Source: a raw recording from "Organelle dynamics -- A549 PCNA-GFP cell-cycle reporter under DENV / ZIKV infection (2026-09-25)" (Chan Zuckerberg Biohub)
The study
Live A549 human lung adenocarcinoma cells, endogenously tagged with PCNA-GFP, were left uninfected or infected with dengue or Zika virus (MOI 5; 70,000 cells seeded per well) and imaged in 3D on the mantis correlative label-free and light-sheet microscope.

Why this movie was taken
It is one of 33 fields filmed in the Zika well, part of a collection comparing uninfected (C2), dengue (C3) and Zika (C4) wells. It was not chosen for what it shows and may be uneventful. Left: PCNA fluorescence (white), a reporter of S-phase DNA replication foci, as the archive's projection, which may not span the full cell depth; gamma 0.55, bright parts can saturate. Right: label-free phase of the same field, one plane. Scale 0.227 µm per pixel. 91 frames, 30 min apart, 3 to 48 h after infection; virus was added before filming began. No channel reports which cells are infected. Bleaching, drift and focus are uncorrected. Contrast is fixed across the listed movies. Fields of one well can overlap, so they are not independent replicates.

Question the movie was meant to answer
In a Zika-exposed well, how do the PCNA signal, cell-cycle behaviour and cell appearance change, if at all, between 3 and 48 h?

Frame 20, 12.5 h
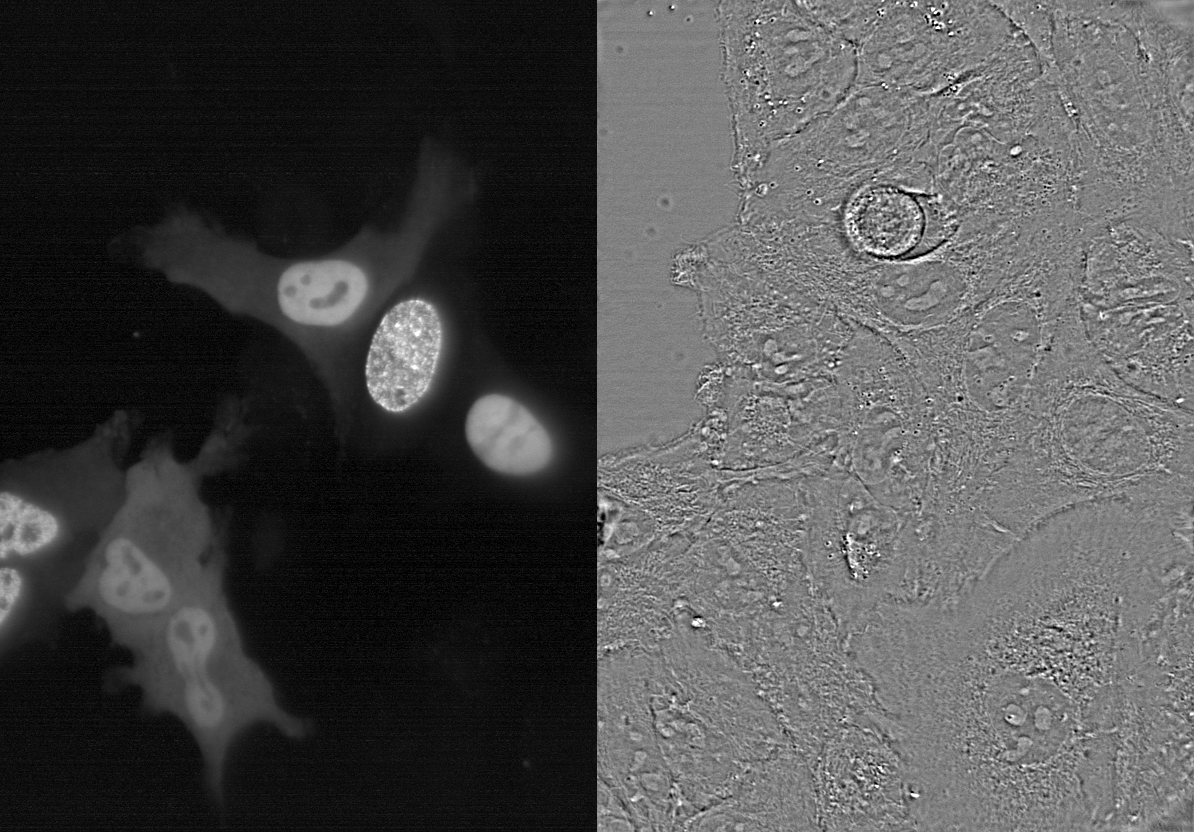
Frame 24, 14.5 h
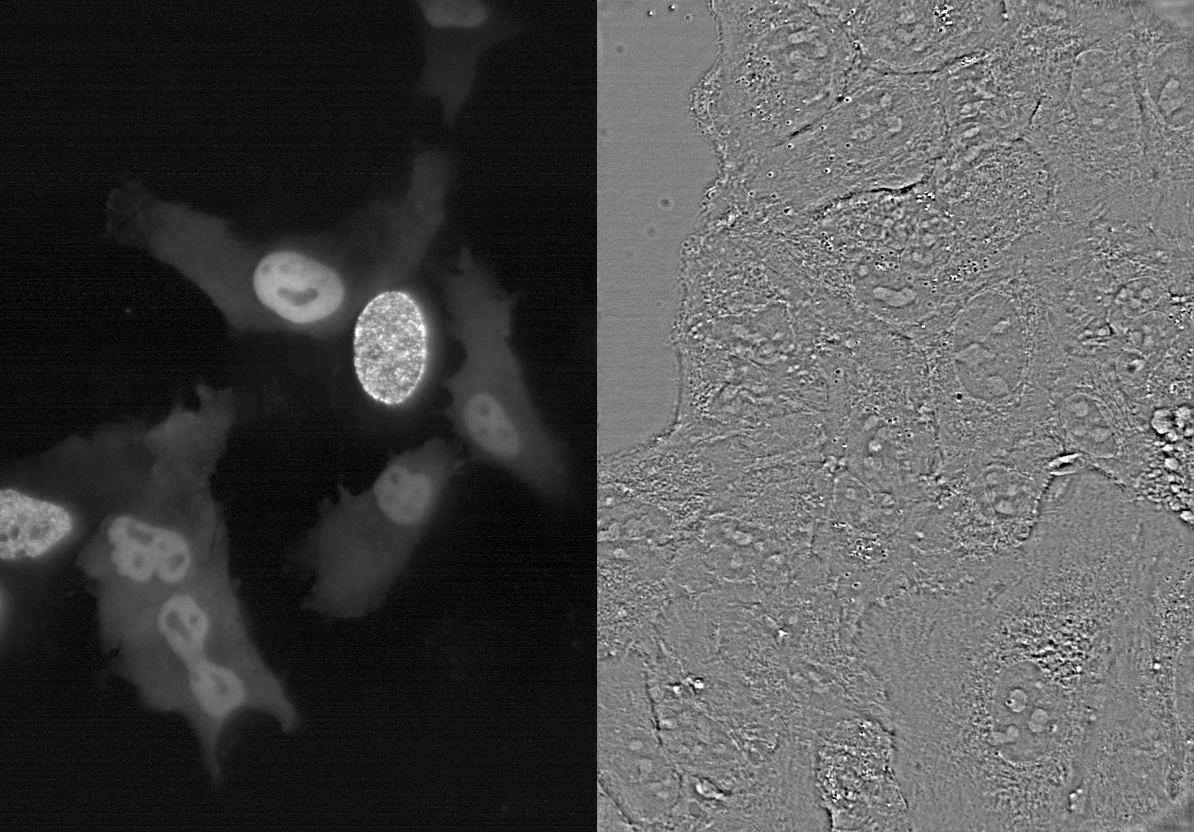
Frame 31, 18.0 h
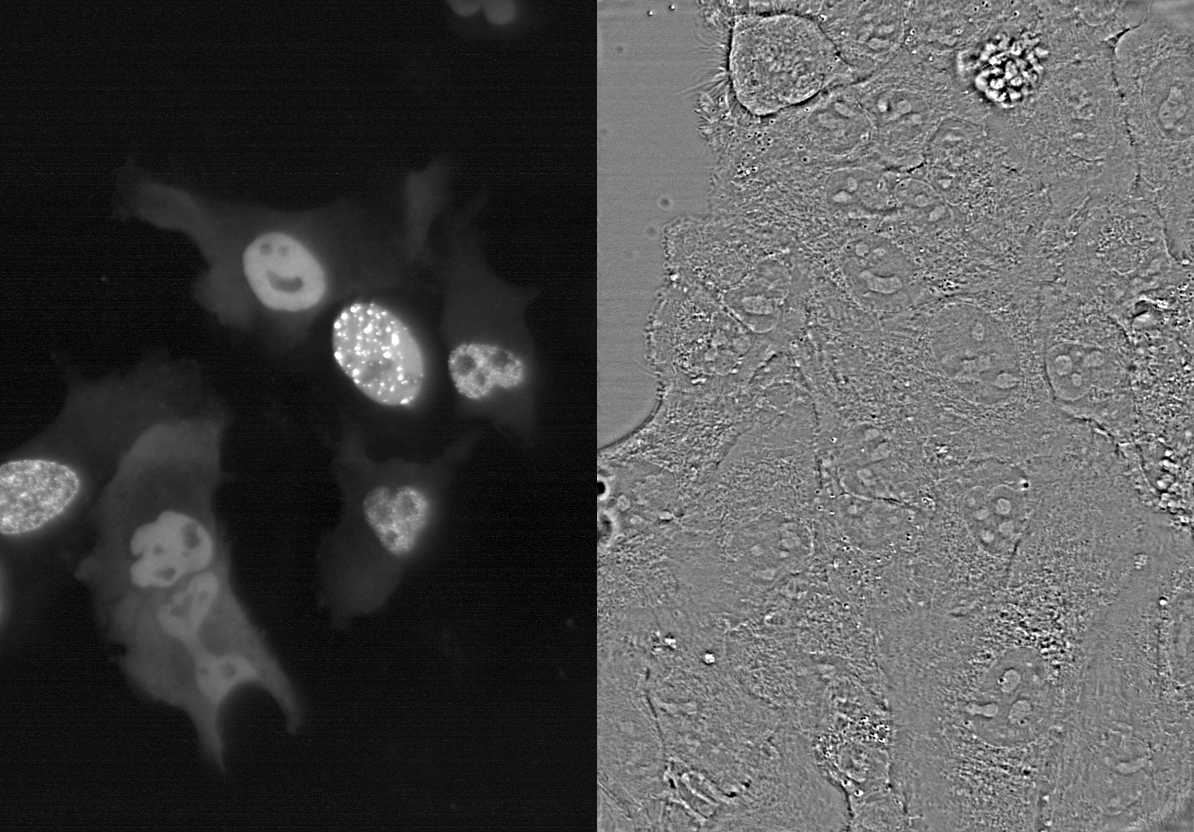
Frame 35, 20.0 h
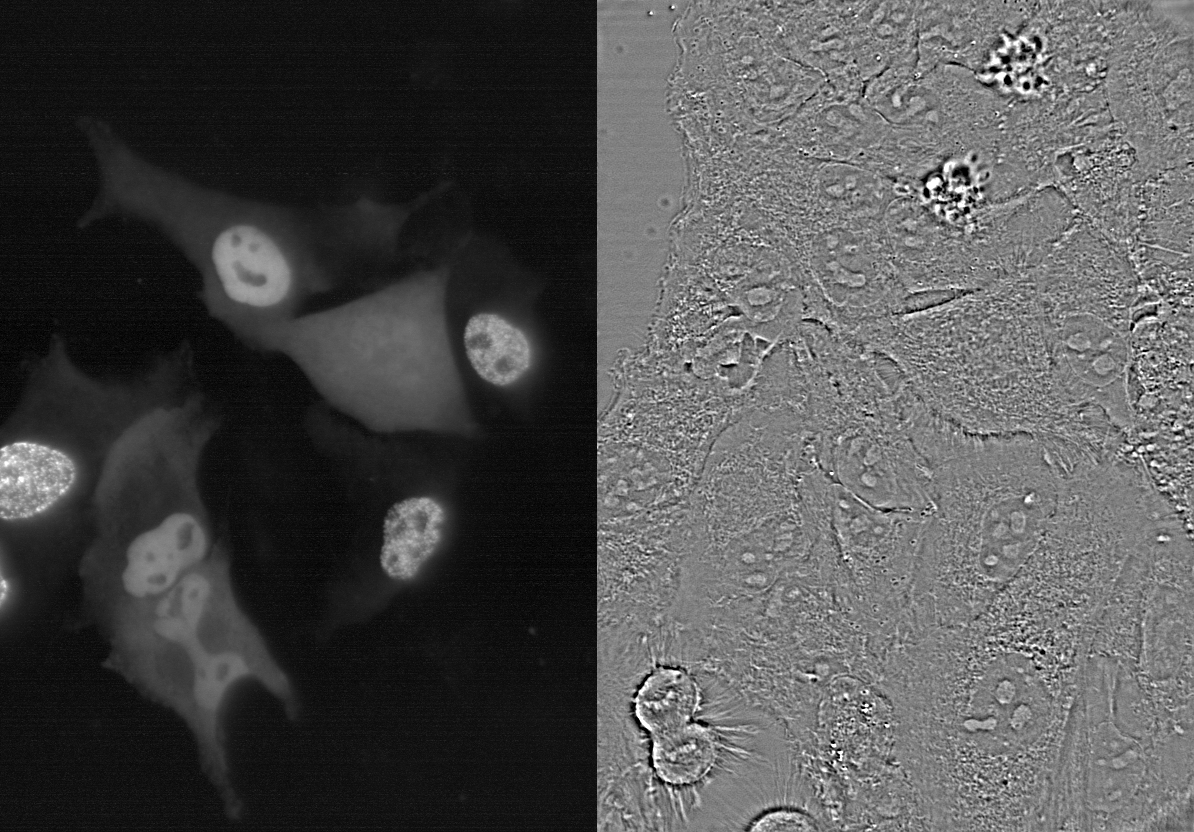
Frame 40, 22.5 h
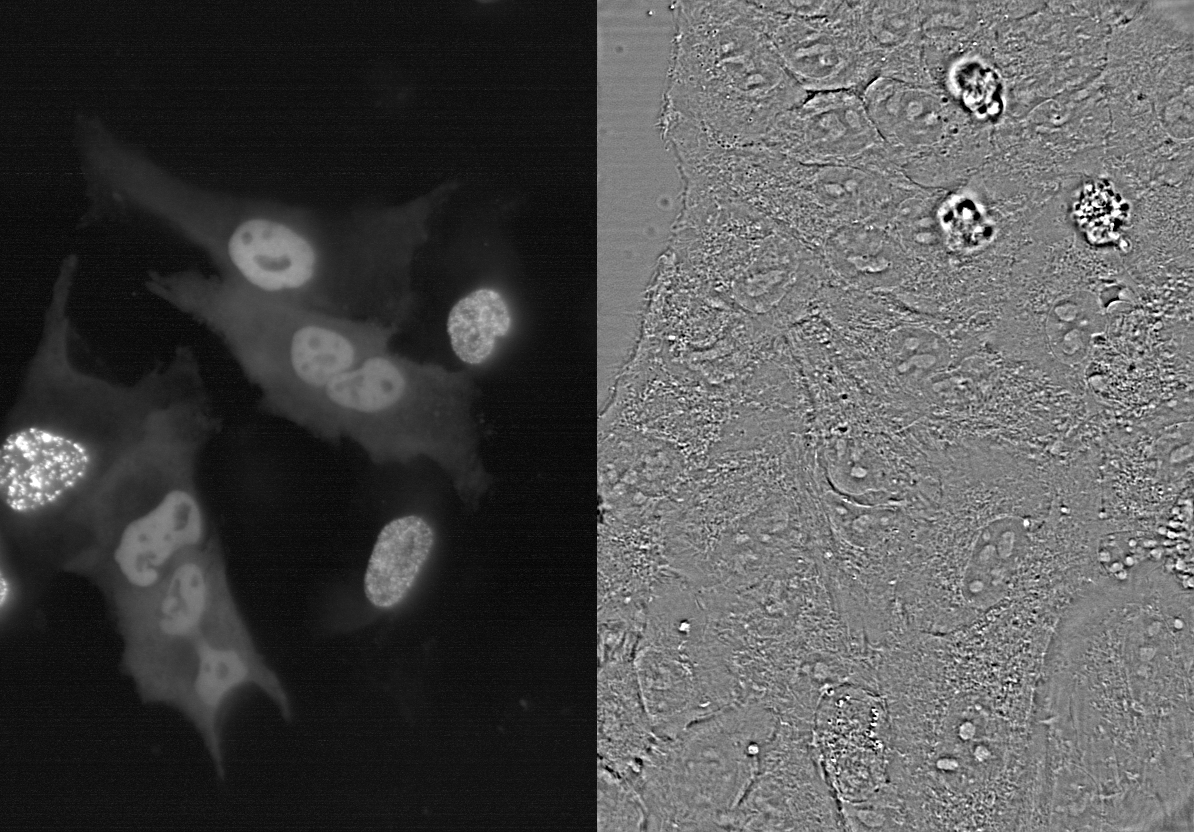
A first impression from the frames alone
One interphase nucleus is drawn into two nucleolus-bearing bodies without a second mitosis. Seen: the nucleus is one rounded body at 9.5 h, waisted by 10.5-12.5 h, joined by a thin neck from about 14.5 h, and appears as two separate smooth bodies with dark nucleoli by about 33.5-36 h. The cell never rounds, and PCNA never fills it as in mitosis. Inference: a slow, mitosis-independent nuclear splitting (karyofission) over about a day, with force from the cytoskeleton or the PCNA-poor zone in the hollow. A chromatin bridge inherited from mitosis could also thin and break, but the initially rounded nucleus argues for later deformation. Unequal DNA in two bodies could help explain why no replication foci appear before death.

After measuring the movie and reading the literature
Post-division nucleus becomes a dumbbell; splitting not shown
In one cell that had just divided, the nucleus pinched into a two-lobed dumbbell within half an hour of looking oval and stayed that way for over a day; its thin bridge faded from view and came back, so a real split was not shown, and similar but less extreme nuclei form in an uninfected field.

First, what could not be tested: whether the two lobes stayed connected. That needs the z-stack or a PCNA exchange experiment. What follows is one nucleus in a projection that may not span the cell, so thinning, or a neck leaving the projected depth, could by itself make the bridge vanish.

The dumbbell is real. A cell divides at about 8-9 h. At 9.5 h its lower daughter has a single oval nucleus; half an hour later that nucleus is waisted, and from 10.5 h it is a dumbbell with nucleoli in both lobes. It keeps this form in one cell outline, with no rounding and no mitotic filling by PCNA, until the cell collapses at 39 h. No replication-foci texture is measured, while the same measure detects S-phase nuclei nearby and in the control.

Completed separation is not supported. The neck signal fell to cytoplasmic level twice and returned both times. At 25.5-27 h it was 0.02-0.08 of body level over about 4 um; by 31 h it was 0.80 and the lobes were plainly joined. At 35.5-36 h, the endpoint first proposed, it was 0.04-0.05 over more than 5 um, then 0.48 by 38.5 h, a partial return. Re-apposition of severed bodies is possible but is the costlier reading. The lobes differ in PCNA brightness from 31 to 36.5 h, but the difference starts when the neck is brightest, so it is not evidence of severance.

The shape change does not need virus. In uninfected C2_0105, both daughters of one division pinch within 4-5 h into nucleolus-bearing lobes, and one looks nearly separate before its lobes broaden together. An earlier dumbbell daughter there replicated and divided, so this shape alone does not explain absent foci. In the other control neither of two daughters was necked, the control neck never fell to cytoplasmic level, and I did not count frequencies, so a virus effect on how often or how far this happens is open. Lobed nuclei also occur in the other Zika fields and, milder, in dengue.

I favour post-mitotic lobulation with a persistent thin neck, about 70%. A mitotic origin stays open: both sisters are misshapen soon after division and PCNA does not report chromatin. A PCNA-poor zone fills the hollow and might deepen it later, as Zika builds juxtanuclear compartments, but the waist is present before that zone is evident. Cause and force are untested. The nearest opened paper shows vimentin-linked lobulation, including in A549; amitotic budding is described for giant tumour cells. What remains new is one time course. The record has no paper.

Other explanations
1) True interphase karyofission, bodies severed before 39 h: about 12%. For: neck at cytoplasmic level at 35.5-36 h over more than 5 um, and a lasting brightness difference from 31 to 36.5 h. Against: an equally deep fade at 25.5-27 h reversed, and signal rises again by 38.5 h.
2) Mitotic segregation error (chromatin bridge or incomplete reassembly) that left two masses joined from the start: about 12%. For: waist within about 1 h of cytokinesis, both sisters misshapen. Against: one smooth oval outline at f14. f13 is weakly contrasted, anaphase falls between frames and PCNA does not show chromatin, so not excluded and not testable here.
3) A separate question, cause: Zika-specific pushing by a juxtanuclear compartment as the initiator, under 10%; as a later modifier, possible. For: a PCNA-poor zone fills the concavity, at about 0.5-0.7 of brighter cytoplasm, and Zika replication compartments are juxtanuclear. Against: the waist is present at 10 h, before the zone is evident in the hollow (about 16.5 h by eye), and one uninfected field makes dumbbells. The zone measure is weak: it also finds cytoplasm at 0.60-0.80 at f16-24 away from the hollow.
4) Two overlapping cells or nuclei: about 1%; one nucleus is followed inside one outline.
5) Splice, drift or saturation: not supported; the adjacent sister nucleus stays sharp while the neck fades. Projection depth itself could produce the fades and is part of the favoured explanation.

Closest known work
Nearest opened: PMC11647624 (passages): perinuclear vimentin gathers at nuclear concavities and causes crumpled/lobulated nuclei in MDA-MB-231; its loss largely prevents TGFb-induced dysmorphia in A549. Same: lobed nuclei, A549 included. Differs: fixed cells in the passages read, no tracked dumbbell, no virus. Left as new: only a half-hourly time course of one post-mitotic dumbbell with a neck that fades and returns.
PMC11394378 (passages opened): commentary on amitosis/neosis, nuclear budding in giant cells. Same: nuclear division without mitosis proposed. Differs: polyploid giant cells, with viable progeny.
PMC13517270 (passages opened): juxtanuclear toroidal Zika replication compartment, SNB-19 and HEK293T. Same: possible identity of the PCNA-poor zone. Differs: no nuclear splitting in the passages read.
PMC13288479 (abstract start in a check, one passage): WNV and ZIKV replication vesicles cluster on one side of the nucleus in A549 and neural progenitors; my nuclear-shape terms returned no such result.
PMC5180086 (search opening only): Zika mitosis abnormalities in neural progenitors.
PMC10822581 (search opening only): toroidal nuclei as a chromosomal-instability marker.

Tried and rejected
Automatic propagated segmentation merged the dumbbell with its touching sister after f26; its areas and counts were not used. The first neck trace was unreliable before f19 because the body windows were wrong; replaced for late frames by hand-read centres and a transverse-maximum profile. The two traces agree on the fades at f46-49 and f66-67. The first control neck measure gave connections that bypass the neck or include the touching sister; centre-line profiles used instead, though these also fluctuate (185-272 at f68-73). Brightness divergence as a test of separation was rejected because it begins when the neck is brightest. Phase did not resolve the neck. Unequal DNA as the cause of absent foci is not testable without a DNA channel; the sister, lobed but not in two bodies, also showed no visible foci up to 41.5 h (by eye).

